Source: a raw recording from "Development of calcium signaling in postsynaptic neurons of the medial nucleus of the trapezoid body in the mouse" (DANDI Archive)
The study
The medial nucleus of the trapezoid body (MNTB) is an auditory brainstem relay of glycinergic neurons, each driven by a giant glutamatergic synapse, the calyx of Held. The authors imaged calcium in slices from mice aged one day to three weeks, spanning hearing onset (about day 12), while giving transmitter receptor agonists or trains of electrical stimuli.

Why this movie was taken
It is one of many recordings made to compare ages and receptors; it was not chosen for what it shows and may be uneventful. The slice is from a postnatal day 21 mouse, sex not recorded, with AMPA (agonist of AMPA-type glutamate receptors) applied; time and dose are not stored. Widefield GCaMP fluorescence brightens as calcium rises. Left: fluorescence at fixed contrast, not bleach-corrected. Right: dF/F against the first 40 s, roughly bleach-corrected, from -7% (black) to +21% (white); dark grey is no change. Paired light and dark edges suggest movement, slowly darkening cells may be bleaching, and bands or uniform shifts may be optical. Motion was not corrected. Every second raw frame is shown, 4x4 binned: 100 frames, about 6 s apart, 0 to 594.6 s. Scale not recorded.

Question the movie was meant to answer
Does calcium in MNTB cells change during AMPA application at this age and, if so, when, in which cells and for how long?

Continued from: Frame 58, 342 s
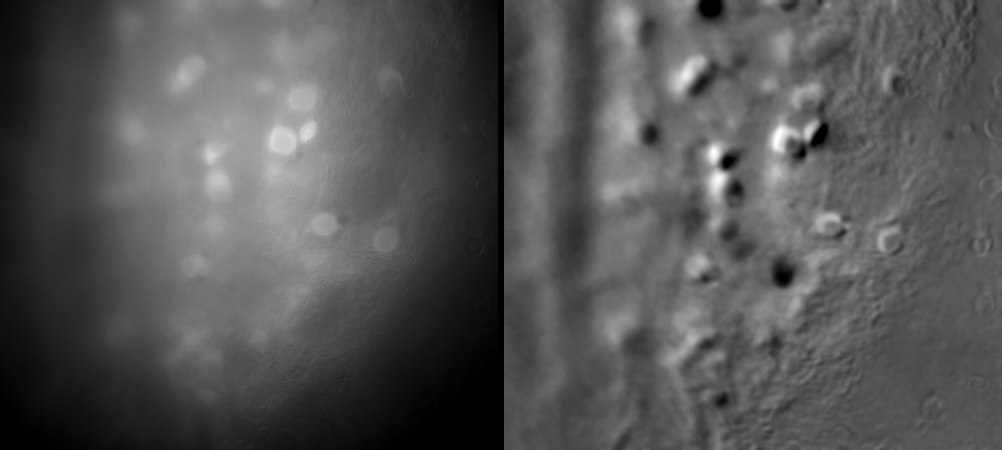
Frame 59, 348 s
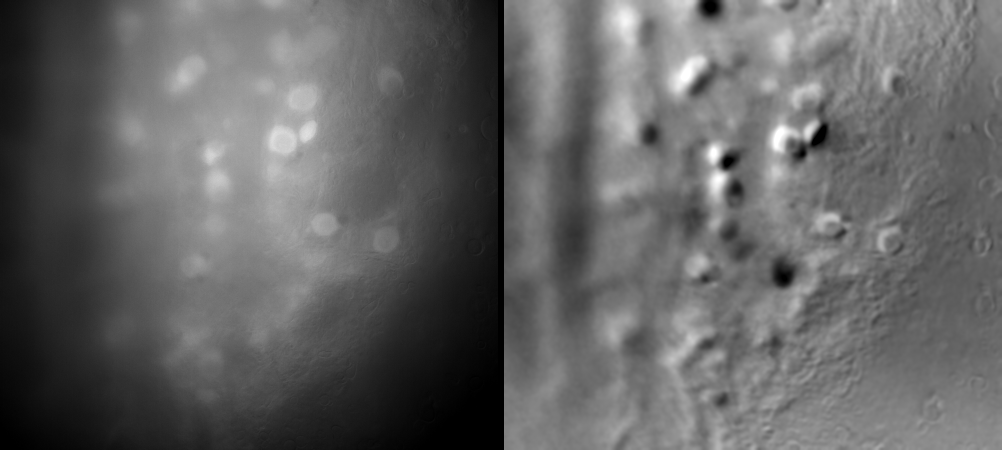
The MNTB neurons show no new calcium response between 342 and 348 s. The lower part of the field brightens slightly in dF/F, but the change crosses cell bodies, haze and cell-free tissue alike and ignores soma outlines. Calcium entering neurons or their dendrites should follow cells, so this is an optical shift rather than a second AMPA response.

Against that lighter background, the small low central soma and the blurred cells beneath it keep the same contrast with their surroundings, so none has gained calcium of its own. The nearer right-hand soma holds its modest rise, which still fits balanced calcium entry and removal, or a lasting focus change. The two faded neurons remain dark, with no sign of recovery, and the displacement edges on the brightest cells are unchanged, so any small calcium load left there stays hidden.

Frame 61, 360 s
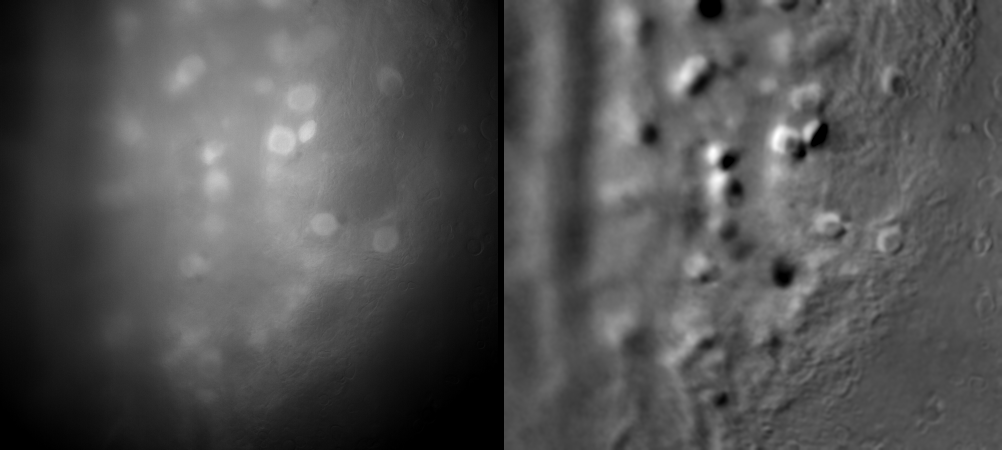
The MNTB neurons show no new calcium response between 348 and 360 s. The lighter background noted at 348 s reverses, and dF/F darkens across cell bodies, haze and cell-free tissue together. Pumps and exchangers lowering calcium would act cell by cell, so this is optical, and its reversal supports the earlier decision not to read the brightening as a second AMPA response.

Relative to their surroundings, the somata hold their contrast. The nearer right-hand soma stays modestly raised, although its signal is strongest along the upper left with a greyer centre, so its supposed new calcium balance remains only tentative.

The two faded neurons do not recover, which still fits reporter loss. The compact dark spot below and left of the elongated cell is different: a blurred soma is still present there in raw fluorescence, displaced from its first position. It keeps only about half of its starting contrast, so the spot mixes displacement with a gradual loss from bleaching, defocus or reporter leak.

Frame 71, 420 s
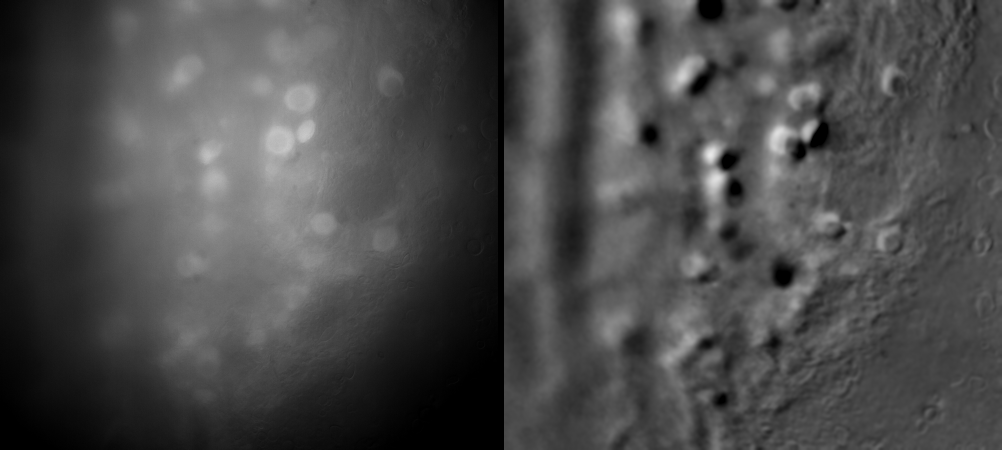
The MNTB neurons stay quiet from 360 to 420 s: no soma gains calcium abruptly across its whole body, so the one population response remains the rise that began by 150 to 156 s. With no sign of a second wave, any remaining AMPA probably drives too little current to raise somatic calcium detectably, through desensitisation or washout.

The cells remain swollen. The soma above the angular pair and the rounded cell beside it now appear as large rings with a paler central nucleus, quite unlike their smaller outlines before the response, so the volume they gained has not been recovered. The slice also creeps again in the same direction: the elongated cell's dark flank deepens, and several somata share bright left edges that calcium entry would not produce.

The nearer right-hand soma holds its contrast but is brightest at its upper left with a greyer centre, much like its neighbour. The new calcium balance I proposed at 324 s is therefore uncertain, and refocusing may explain much of that late rise.

The two faded neurons show no recovery, which favours lasting reporter loss. The blurred soma below the elongated cell, still visible at 360 s, dims further by 420 s.

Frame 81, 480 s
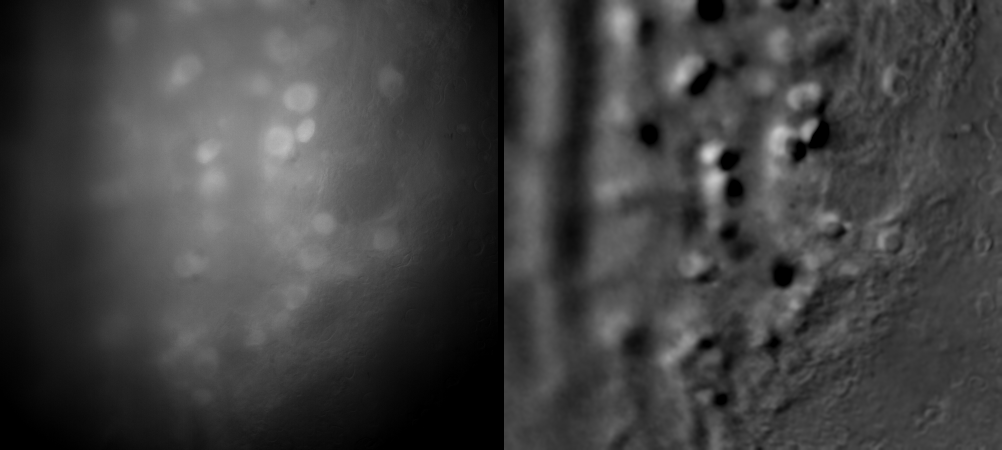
A third MNTB neuron, the blurred soma below and left of the elongated cell, loses its GCaMP signal between 420 and 456 s. Its contrast had been declining for minutes, but it now falls by more than half in about 36 s and by 480 s the cell has almost merged with the haze. Neighbours shift little over the same period and do not fade alongside it, so bleaching or drift alone is unlikely. As in the two earlier cases, a failing membrane leaking reporter is the likeliest reading. After minutes of swelling in this tissue, osmotic or calcium injury could contribute, but defocus of this blurred cell cannot be excluded.

The other neurons show no second AMPA response. The nearer right-hand soma looks duller as the whole field fades, yet it keeps nearly all of its contrast with the tissue around it, so its late rise is not clearly being cleared. Below it, large rounded somata that were indistinct at the start come into view in raw fluorescence. No calcium transient accompanies them, so the focal plane or the swelling tissue has probably brought deeper cells into focus.

The elongated cell and the off-centre-oval neuron keep their displaced bright and dark sides. The two earlier faded neurons do not recover.

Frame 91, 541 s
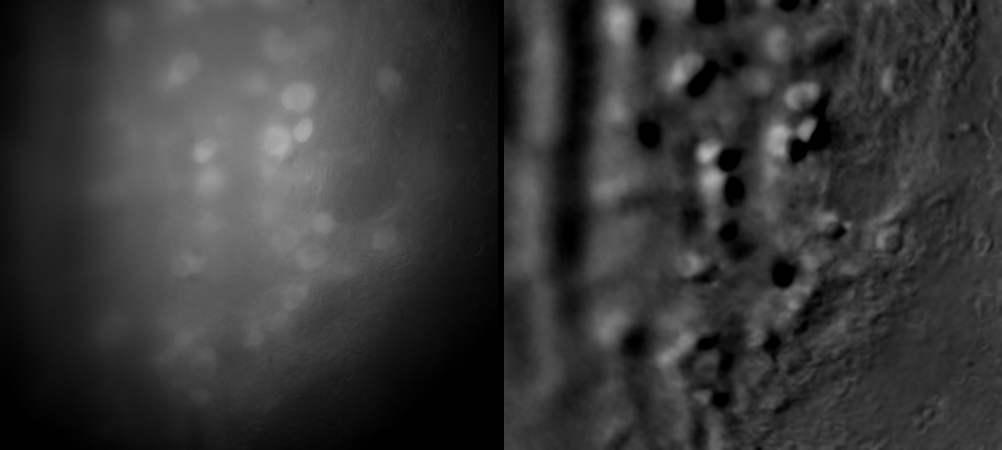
The MNTB neurons remain quiet from 480 to 541 s, with no second AMPA response and no soma abruptly gaining or losing calcium on its own. By 541 s dF/F darkens across cell bodies, haze and cell-free tissue together; calcium removal or reporter loss would follow individual cells, so this part is optical. The slice also moves on by a further step toward its upper left, so the wider dark flanks beside the angular cell and the central neurons combine that dimming with continuing displacement.

The enlarged somata do not shrink back. The rounded cells below the nearer right-hand soma become clearer in raw fluorescence, their paler centres probably marking nuclei, as deeper neurons continue to come into focus. A tissue that swells and lifts would do this, though simple focus drift would look the same.

The nearer right-hand soma holds up when judged against its surroundings, which gives no support for ongoing calcium clearance there. The three faded neurons have not recovered, the second more than five minutes after it lost its signal. This continues to favour lasting reporter loss, although without a viability marker the movie cannot confirm membrane failure.

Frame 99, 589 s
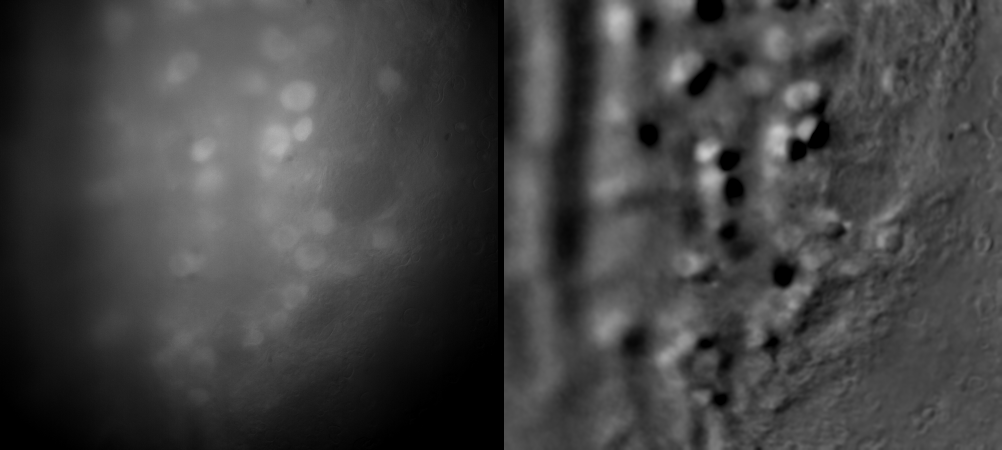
The MNTB neurons stay quiet from 541 to 589 s: no soma raises or clears calcium on its own. The field lightens slightly by 589 s, across cell-free tissue as well as cells, reversing part of the darkening at 541 s and supporting an optical cause. The paired edges on the brightest somata change little, so drift has slowed without stopping.

The population therefore shows one AMPA response, led by one neuron at 150 s, joined by most at 156 to 162 s, held to about 168 s and then waning over minutes, with no recurrence. The right-hand somata were almost back to their earlier signal by 210 to 222 s, while stronger responders still held about half of their rise then. Desensitisation, calcium channel inactivation or washout could each have ended it. Swelling followed the calcium rise and, unlike it, has not reversed, as if the neurons cleared much of their calcium but not the ions and water taken up with it.

The three faded neurons remain dark, which still favours reporter loss. The nearer right-hand soma neither rises nor fades sharply, leaving its earlier late rise unexplained.

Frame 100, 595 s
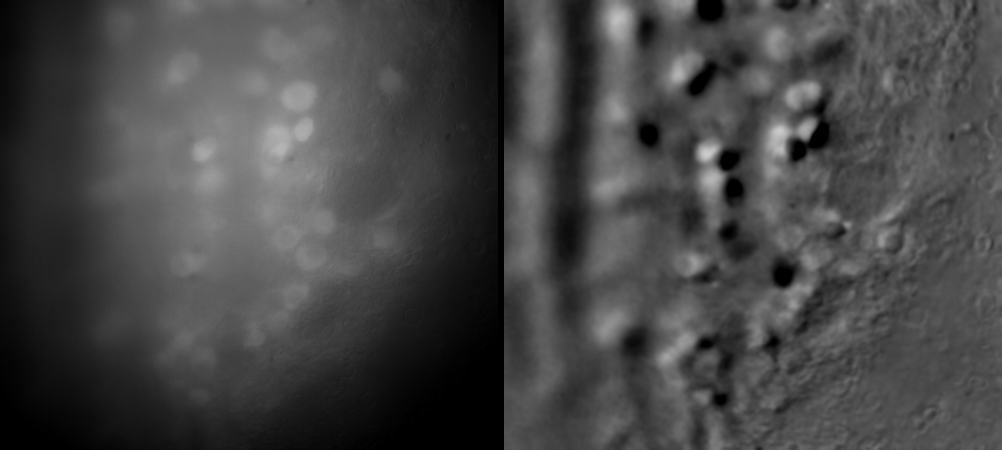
The MNTB neurons end the recording quiet: from 589 to 595 s no soma gains or loses calcium, and the dF/F pattern is essentially unchanged. Without a second rise, the movie's answer remains one response, beginning at 150 to 156 s in many but not all neurons, and losing half of its somatic signal over roughly the next one to two minutes. AMPA is its likeliest cause, although the application time is not stored.

The soma above the angular pair is still brighter than its starting level across most of its body, beside a dark lower right flank. It is much larger and rounder than before the response, so swelling, displacement and refocusing probably account for this more than calcium held since the response, but a small sustained load cannot be excluded.

The three faded neurons remain dark, still consistent with reporter loss.

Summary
MNTB principal neurons relay calyx of Held excitation as glycinergic inhibition. Bath AMPA bypasses the calyx, and calcium can enter through AMPA receptors, depolarisation-opened calcium channels, or both, until pumps, exchangers and mitochondria clear it.

Before 144 s no neuron responded, but one top-edge soma lost its signal at 72-96 s and a deep central one faded gradually from the start. The off-centre-oval neuron raised calcium first, by 150 s; most responders joined at 156 s and a few more at 162 s. The response held to about 168 s, then waned over minutes. From about 168 s somata also enlarged and did not shrink back. A second neuron lost its signal at 210-222 s and a third at 420-456 s. One right-hand soma brightened again from about 264 to 300 s and largely kept that contrast, probably partly through refocusing. No population response recurred by 595 s.

The slice crept throughout. Rounded somata indistinct at the start came into view late, so swelling tissue or a shifting focal plane changed which cells were seen.

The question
Largely yes. Calcium rose once, starting at 150-156 s, across whole somata in both raw GCaMP and dF/F. The clearest responders were the off-centre-oval neuron, the elongated cell, the angular cell's rounded neighbour and the soma above the angular pair, each about 65-75% brighter above its surroundings at peak; the two right-hand somata gained about 40-70%, and blurred cells rose too. The patchy and angular somata did not clearly respond. Followed as they moved, the right-hand cells had lost half of their rise by about 200 s and nearly all by 222 s; the others lost half at about 210-265 s, with a small remainder to about 300 s or later that swelling, bleaching and focus make uncertain. The haze among the cells rose about 13%, peaked near 186 s and fell to its earlier level by about 360-420 s, probably from deeper neurons and dendrites. AMPA is the likely cause: its timing is unrecorded, but other slices given AMPA in this dataset rise at a similar time.

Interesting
1. After the response, somata swelled. The angular cell's rounded neighbour gained over a fifth in radius by 222 s and the elongated cell over half its width by 300 s, whereas sizes were flat before 156 s despite drift. Automatically chosen cells in other AMPA slices enlarged after their rises too; in an electrically stimulated slice, followed for only about three minutes, they changed much less. Ion and water entry is the likely cause, with moderate confidence; refocusing contributes. In other neurons, sodium and chloride accumulation increases volume (PMC10471688). Test with volumetric imaging of a structural marker, with an AMPA receptor blocker and with low chloride.

2. Three neurons lost signal without recovery, at 72-96 s, 210-222 s and 420-456 s. Membrane failure with reporter leak is likeliest, with moderate confidence; defocus, especially for the blurred third cell, or a fall from high resting calcium remains possible. The first preceded the response, and one soma in another slice also faded before its AMPA rise, so AMPA need not be responsible. Test with a viability dye, a calcium-insensitive fluorophore and vehicle controls.

3. Responders differed in onset and duration: the off-centre-oval neuron led by about 6 s, and the crisp right-hand cells recovered first. This could reflect drug access, receptor number or calcium handling; the difference is fairly secure, its cause is not. Test with local AMPA puffs at known depth, calcium channel blockers, and cyclothiazide to reduce desensitisation.

